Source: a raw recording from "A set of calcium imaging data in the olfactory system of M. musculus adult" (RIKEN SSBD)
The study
Two-photon GCaMP imaging in living adult mice of olfactory sensory neurons, their axon terminals in bulb glomeruli, and mitral/tufted cells, comparing activity during nasal airflow and during odors at several dilutions.

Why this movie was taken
It is one trial of a concentration series (octylamine, "Pna" and blank trials). The label "Pna8100" is read as probably phenethylamine, 1:8100. The mouse is tracheotomized, with artificial sniffing, one cycle per 0.6 s (inferred). GCaMP3 is in mitral/tufted cells; that these are dendrites in glomeruli is inferred. Both panels show the same 509 x 24 µm strip, enlarged 3x. Top: fluorescence (gray, lightly smoothed). Bottom: dF/F against the mean of 48-53 s (4 µm blur, detector offset not subtracted): black no change, red +30%, yellow +80%, white +150% or more, blue -25%, cyan -50%. There are 207 frames, 0.106 s apart, each the mean of 3 scans, covering 48.0-69.8 s of a 73 s recording. Stimulus times are not recorded; onset near 55 s is inferred from other trials and unconfirmed here. No motion or bleaching correction. The recording was not chosen for its content and may be uneventful.

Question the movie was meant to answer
Does fluorescence in the strip change around the presumed odor time or with the sniff cycle and, if so, where, when and in which direction?

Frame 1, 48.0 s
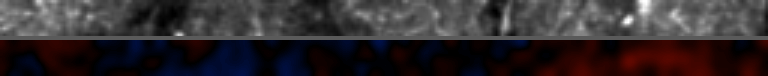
Mitral and tufted cells, the output neurons of the olfactory bulb, each send an apical dendrite into a glomerulus, where it branches into a tuft. There it receives glutamate from the axons of olfactory sensory neurons that share one odorant receptor, while periglomerular and short-axon cells shape that input by inhibition. Depolarization and spikes that spread into the tuft let in calcium, which GCaMP3 reports over a few hundred milliseconds. The indicator should therefore smooth each 0.6 s sniff but may still show it. From other work, airflow alone can drive these cells, because some sensory neurons respond to mechanical pressure. The trial asks how an amine odor, probably phenethylamine, adds to or suppresses that drive.

Before the presumed odor, the labelled neuropil is dense and finely textured, with a few bright profiles that are probably thicker dendrites. The dark gaps between are probably blood vessels or unlabelled cells. Activity is already uneven: calcium signal is modestly above its own baseline mean, by less than about 30%, across the neuropil around the brightest profiles, and slightly below it beside a dark gap far from there. This could be one phase of sniff-driven activity, a slow spontaneous fluctuation or slight tissue movement; a single frame cannot tell them apart.

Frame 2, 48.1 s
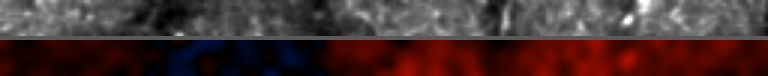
Calcium is now rising together in the tufts of many mitral and tufted cells. Within about 0.1 s, neuropil that sat near baseline, between the central dark gap and the narrower one beside the bright profiles, climbs to roughly 10-15% above it. The already active neuropil around those profiles also rises, to about 10% or a little more, and the far end rises only faintly. The raised stretch spans nearly 300 µm, wider than a typical mouse glomerulus (about 50-100 µm), so several glomeruli are probably involved. Sister cells within one glomerulus can be synchronized by shared glutamate and gap junctions, but synchrony across glomeruli suggests a common drive, probably an inhalation exciting airflow-sensitive sensory neurons.

The neuropil between the two larger dark gaps stays slightly below baseline, perhaps because its inputs are weaker, inhibited or later, which argues against a uniform brightness change. The profiles keep their places, so sideways movement is small, but axial movement remains possible. Recurrence every 0.6 s would support sniff drive.

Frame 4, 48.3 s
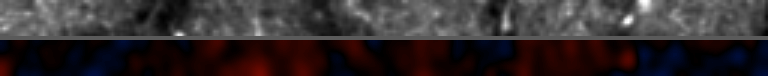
The broad rise fades while a neighbouring group of tufts brightens, so the strip does not behave as one synchronous population. Neuropil from the central dark gap to the bright profiles is still about 10% above baseline at 48.2 s, then falls to roughly 2-4% by 48.3 s; the tissue beyond the profiles was already falling and is now just below baseline. Meanwhile the neuropil between the two larger dark gaps, earlier just under baseline, climbs over both steps to about 5% above it, and more in patches.

Glomeruli can follow airflow at different sniff phases, through differing receptor sensitivity or local inhibition, and that could explain the opposite trends. The speed of the fall does not rule out calcium. Purified GCaMP3 unloads calcium with a half-time of about 0.13 s at body temperature (PMC4630588), so losing about 7% of total fluorescence in 0.1 s is plausible if tonic activity keeps part of the indicator loaded. Slight axial movement is not excluded, but opposite changes in adjacent groups would need local tilting. The small compact profile stays modestly raised.

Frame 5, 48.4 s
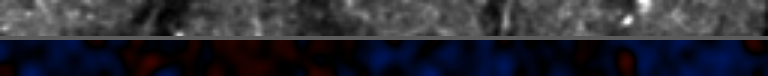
Calcium signal now falls slightly below its own average in most tufts, completing the decline that began after the broad rise. Neuropil between the central and narrow dark gaps, tissue beyond the bright profiles and that at the opposite end are about 3-5% under baseline; the stretch just before the profiles is only about 1% under. Between the two larger dark gaps the signal weakens too, but stays slightly raised. That group is therefore better described as lagging its neighbours than as moving opposite to them.

Because baseline averages many sniffs, a dip below it need not mean inhibition; it could simply be the trough between inhalations. Falling about 0.3 s after the rise, it would suit a 0.6 s cycle, but less than one cycle has been seen. The decline has taken two to three frames, a pace that calcium unloading from GCaMP3 can produce, though slight axial movement would look similar. The small compact profile is now only slightly above baseline.

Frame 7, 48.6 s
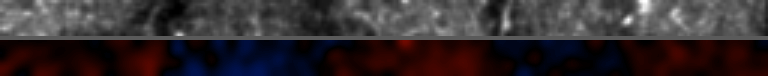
Calcium rises again in several groups of tufts about 0.5 s after the previous broad rise, the first hint of a rhythm near the 0.6 s sniff cycle. Dips of 3-5% fade toward baseline by 48.5 s, then neuropil just past the central dark gap, beyond the bright profiles and at the opposite end climbs to about 3-6% above it. GCaMP3 can rise this quickly when a sniff-driven burst opens calcium channels.

The tufts between the two larger dark gaps fall to about 4% below baseline, again out of step with their neighbours. Because these divisions roughly follow the gaps, they may mark glomeruli with different sniff phases. The repeat is imperfect, however: neuropil between the narrow dark gap and the bright profiles rose last time but now sits just below baseline. Slight axial movement at a breathing rhythm could also recur, so one repeat does not settle the cause.

The small compact profile no longer stands out, weakening my suggestion of independent dendritic activity.

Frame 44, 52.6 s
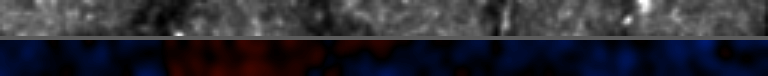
The tufts have kept up a steady sniff-paced rhythm for four seconds, with no sustained rise or fall before the presumed odor. Their calcium signal cycles every 0.60 s, the artificial-sniff period, and typically swings about 3-7% either side of its mean. The strongest swing lies between the central and narrow dark gaps.

The order is fixed. The tufts beyond the bright profiles lead by about 0.06 s, those between the central and narrow gaps and those just before the profiles peak together, and the group between the two larger gaps follows about 0.16 s later. Now most have dropped slightly below baseline while that last group stays raised. Phase is nearly uniform inside each stretch of 80-90 µm and jumps at a dark gap or at the bright profiles, so each stretch is probably one glomerulus whose sensory input or local inhibition sets its timing. In other work, patterned airflow drives sensory axons in about half of glomeruli, by differing amounts (PMC13116878).

Sideways movement at this rhythm is at most about 0.05 µm, and the falls are compatible with GCaMP3 decay. Axial rocking cannot be measured in one plane, but it would not readily produce such sharp borders, so neural drive is now much the likelier cause.

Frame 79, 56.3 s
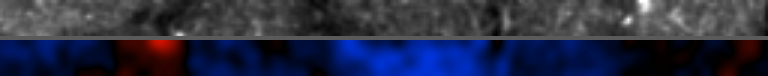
The tufts between the central and narrow dark gaps have entered a sustained low-calcium state, the first change here that outlasts a sniff. They crest normally at 54.8 s, then almost miss the next sniff peak and sink with a time constant of about 0.3 s, close to GCaMP3 decay. They settle 12-18% below baseline, under their ordinary sniff troughs, with a small ripple. This suggests that tonic as well as sniff-driven activity has been lost.

The timing suits the presumed odor, but a blank trial of the series shows a weaker drop in the same tufts, to about 9% below baseline, from the same sniff. Part of the effect therefore probably comes from the delivery itself, such as altered airflow or a trace odor, and the odor may deepen it through periglomerular and short-axon cells or reduced sensory input.

The tufts beyond the bright profiles fall to about 7% low, then begin swinging more strongly at 55.9 s, to about 15% above baseline on average. This suggests odor input added to sniff drive. Because it starts more than one sniff after the suppression, these tufts cannot have triggered it. The late-phase group between the larger gaps loses its peak and sinks about 5%.

A local rise of about 25% fills the upper part of the dark gap beside that group from about 55.3 s. It is slow and barely sniff-modulated, so it may be a weakly labelled process, though dim tissue exaggerates small shifts. The bright profiles hold steady brightness and place, which argues against drift.

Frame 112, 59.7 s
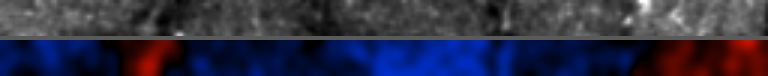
The split state persists about three seconds later: tufts between the central and narrow dark gaps remain roughly 12-17% below baseline throughout the cycle, with a small sniff ripple. Those beyond the bright profiles stay active on every sniff, cycling from about 3-5% above baseline at their minimum to about 15-18% at their crest. Sniff-locked excitation is probably riding on a sustained odor input, with GCaMP3 summing calcium across sniffs. Their activity ends sharply at the bright profiles, probably a glomerular border. In a blank trial these tufts show no such sustained rise, so the excitation is a better candidate for a response to this odor than the suppression.

A shallower low state has spread. The group between the two larger gaps sinks to about 7% below baseline and its rhythm shrinks by more than half. Neither change appears in the blank, so weak odor-driven inhibition or loss of sensory drive is plausible there. Tufts just before the profiles are also about 5% low.

The small compact profile waxes and wanes with the tufts just before the bright profiles, so it probably belongs to their glomerulus. In the dark gap, the rise has moved from the upper part onto a thin oblique process, which gained brightness from about 58 s and peaked near 59 s. I would replace "weakly labelled process" there with a dendrite that has either gained calcium or shifted into focus; octylamine trials show a similar slow rise and the blank does not, which favours a stimulus-linked change over chance drift.

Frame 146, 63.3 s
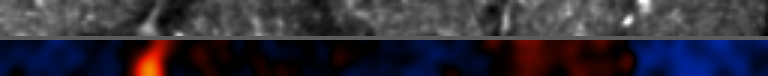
The balance between neighbouring tuft groups reverses within about two seconds, in a clear order. The tufts beyond the profiles first fire their largest response, jumping from about 13% to 37% above baseline between 61.0 and 61.25 s. They reach 26% on the next sniff, then decay to slightly below baseline by 62.7 s. The tufts between the narrow dark gap and the profiles begin rising at the same time as that burst, hold about 10-16% above baseline from about 62 to 63.2 s, and are fading by 63.3 s. Only at 61.8 s do the tufts between the central and narrow gaps recover, resuming sniff peaks within about 0.2-0.3 s.

The timing suggests the stimulus has ended: octylamine responses in this strip switch on at 55.0-55.2 s and begin falling near 61.4 s, and the blank's suppression ends near 61.4 s. The large burst could come from a flow or odor change at valve closure, or from released inhibition. The raised group spans about 80 µm with sharp borders, suggesting one glomerulus with an offset response or rebound. It also reactivates after 1:8100 octylamine. Because its rise precedes recovery of the suppressed tufts, their recovery cannot have caused it.

The oblique process did not rise steadily: it dimmed until about 61 s, then brightened again to a local peak of roughly 50% at 63.3 s. The compact profile brightens with the active glomerulus. Region-specific timing and steady landmarks make axial drift a weak explanation for the group changes.

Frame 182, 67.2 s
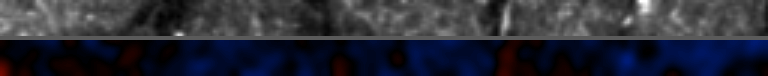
The strip has largely returned to its earlier low-amplitude rhythm, as expected if an odor-evoked state has ended. Tufts between the central and narrow dark gaps crest at about 5% above baseline, with the opposite end slightly earlier and smaller. The group between the larger gaps again follows by about 0.15 s, regaining its lost late-phase peak. Tufts between the narrow gap and the bright profiles lost their sustained rise by about 64.2 s, flared again on two sniffs near 65.0 and 65.6 s (about 10% and 7%), and now cycle just below baseline. Their late activation therefore faded in bouts rather than ending at once.

Tufts beyond the profiles are the exception: once the most active, they still follow each sniff but around a mean about 7% low, dipping to 13%. Adapted sensory neurons or lingering inhibition could reduce their drive. Bleaching is unlikely, because neighbouring groups recover nearly to baseline, and the same tufts also undershoot after strong octylamine responses but hardly after the blank.

The oblique process faded smoothly over about two seconds and reached baseline near 65.5 s, but remains faintly visible in place. That weakens my one-way drift explanation and makes a slow dendritic calcium transient more plausible, although a reversible focus shift would look similar.

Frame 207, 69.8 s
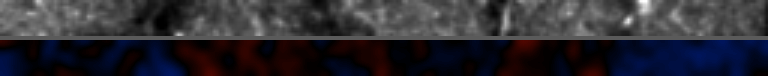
The tuft groups end the trial cycling in the same order as before the presumed odor. Tufts beyond the bright profiles climb first, those between the central and narrow dark gaps crest at about 4% above baseline roughly 0.1 s later, and the group between the larger gaps is rising now, about 0.6 s after its previous rise. The 0.60 s period and these phase steps persist across the trial and recur in a blank, so they are set by sniffing, with each glomerulus's phase probably fixed by its sensory input and local inhibition.

The tufts beyond the profiles swing from about 13% below baseline up to about 1% below it. Their rhythm survives around a lower mean, which most likely reflects adapted input or lingering inhibition after their strong activity.

Overall, the slow regional changes were transient and fit the stimulus window seen in octylamine trials. The excitation beyond the profiles, the weak suppression between the larger gaps and the oblique process are absent from a blank, so they are the best candidates for odor effects. The main suppressed group also dips in the blank, less deeply, so odor is only part of its cause. Calcium decay can account for the rapid falls without movement, though axial shifts cannot be measured in one plane. One blank and no recorded stimulus times leave odor causation probable rather than proven.

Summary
Mitral and tufted cell dendrites receive sensory-neuron glutamate in glomeruli, shaped by local inhibition; GCaMP3 reports the resulting calcium. From 48 to about 55 s, tuft groups 80-90 µm wide, probably single glomeruli, cycle every 0.60 s, about 3-7% around their mean. Their order is fixed: tufts beyond the bright profiles lead by about 0.07 s, and those between the larger dark gaps lag by about 0.16 s.

From about 55.0 s, tufts between the central and narrow gaps fall over roughly half a second and stay 12-18% low until about 61.7 s. From 55.9 s, tufts beyond the profiles swing up to 15-18% on each sniff. They burst to 37% at 61.25 s and then fall below baseline. Tufts just before the profiles start rising with that burst, hold 10-16% until about 63.2 s, and flare again near 65 s. By 67.2-69.8 s most groups cycle as before, but the once-active tufts keep a mean about 7% low. Sustained odor input probably explains the excitation; inhibition or reduced sensory drive, partly from the delivery itself, probably explains the suppression.

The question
Yes, in place and direction; odor as the cause is only partly supported. Tufts between the central and narrow gaps drop about 15% from 55.0 to 61.7 s, those between the larger gaps about 6%, while those beyond the profiles rise about 10% on average. These times match the octylamine window in this strip, about 55.0 to 61.4 s.

In a blank trial, the tufts between the central and narrow gaps also drop, about 9%, over nearly the same window, so that suppression is not purely an odor effect. The excitation beyond the profiles and the weak suppression between the larger gaps are absent there.

A 0.60 s rhythm runs throughout and in the blank, reduced about threefold in the suppressed tufts. Phase steps at group borders, sideways movement of at most about 0.05 µm at this rhythm, and falls compatible with GCaMP3 decay all favour neural sniff locking. Axial movement cannot be measured in one plane, stimulus times are unrecorded, and only one blank was compared.

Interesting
1. Suppression begins with one nearly missed sniff peak, goes below the ordinary sniff troughs (about 5-9% under baseline), and precedes excitation beyond the profiles by more than one sniff. It also occurs, more weakly, in the blank and deepens at high octylamine concentration. Loss of tonic and sniff-driven activity is likely; excitation in this neighbour cannot have started it. Moderately confident. Image sensory terminals while switching clean air, and block GABA receptors locally.

2. Near the stimulus end, one glomerulus bursts and its neighbour starts rising with it, about half a second before the suppressed tufts recover. The neighbour also reactivates after 1:8100 octylamine, so an offset response or rebound is plausible; a flow or odor transient at valve closure is the main alternative. Moderately confident that it is not drift, less about cause. Vary odor duration and record airflow.

3. The dark gap brightens in two slow waves, peaking near 59 and 63.3 s, the later brightness lying on a thin oblique process; it is back at baseline by about 65.5 s. Octylamine trials show similar slow rises and the blank none, so it is stimulus-linked. It could be slow dendritic calcium or a vessel-linked focus shift. Low to moderate confidence. Repeat with a calcium-insensitive label and several focal planes.

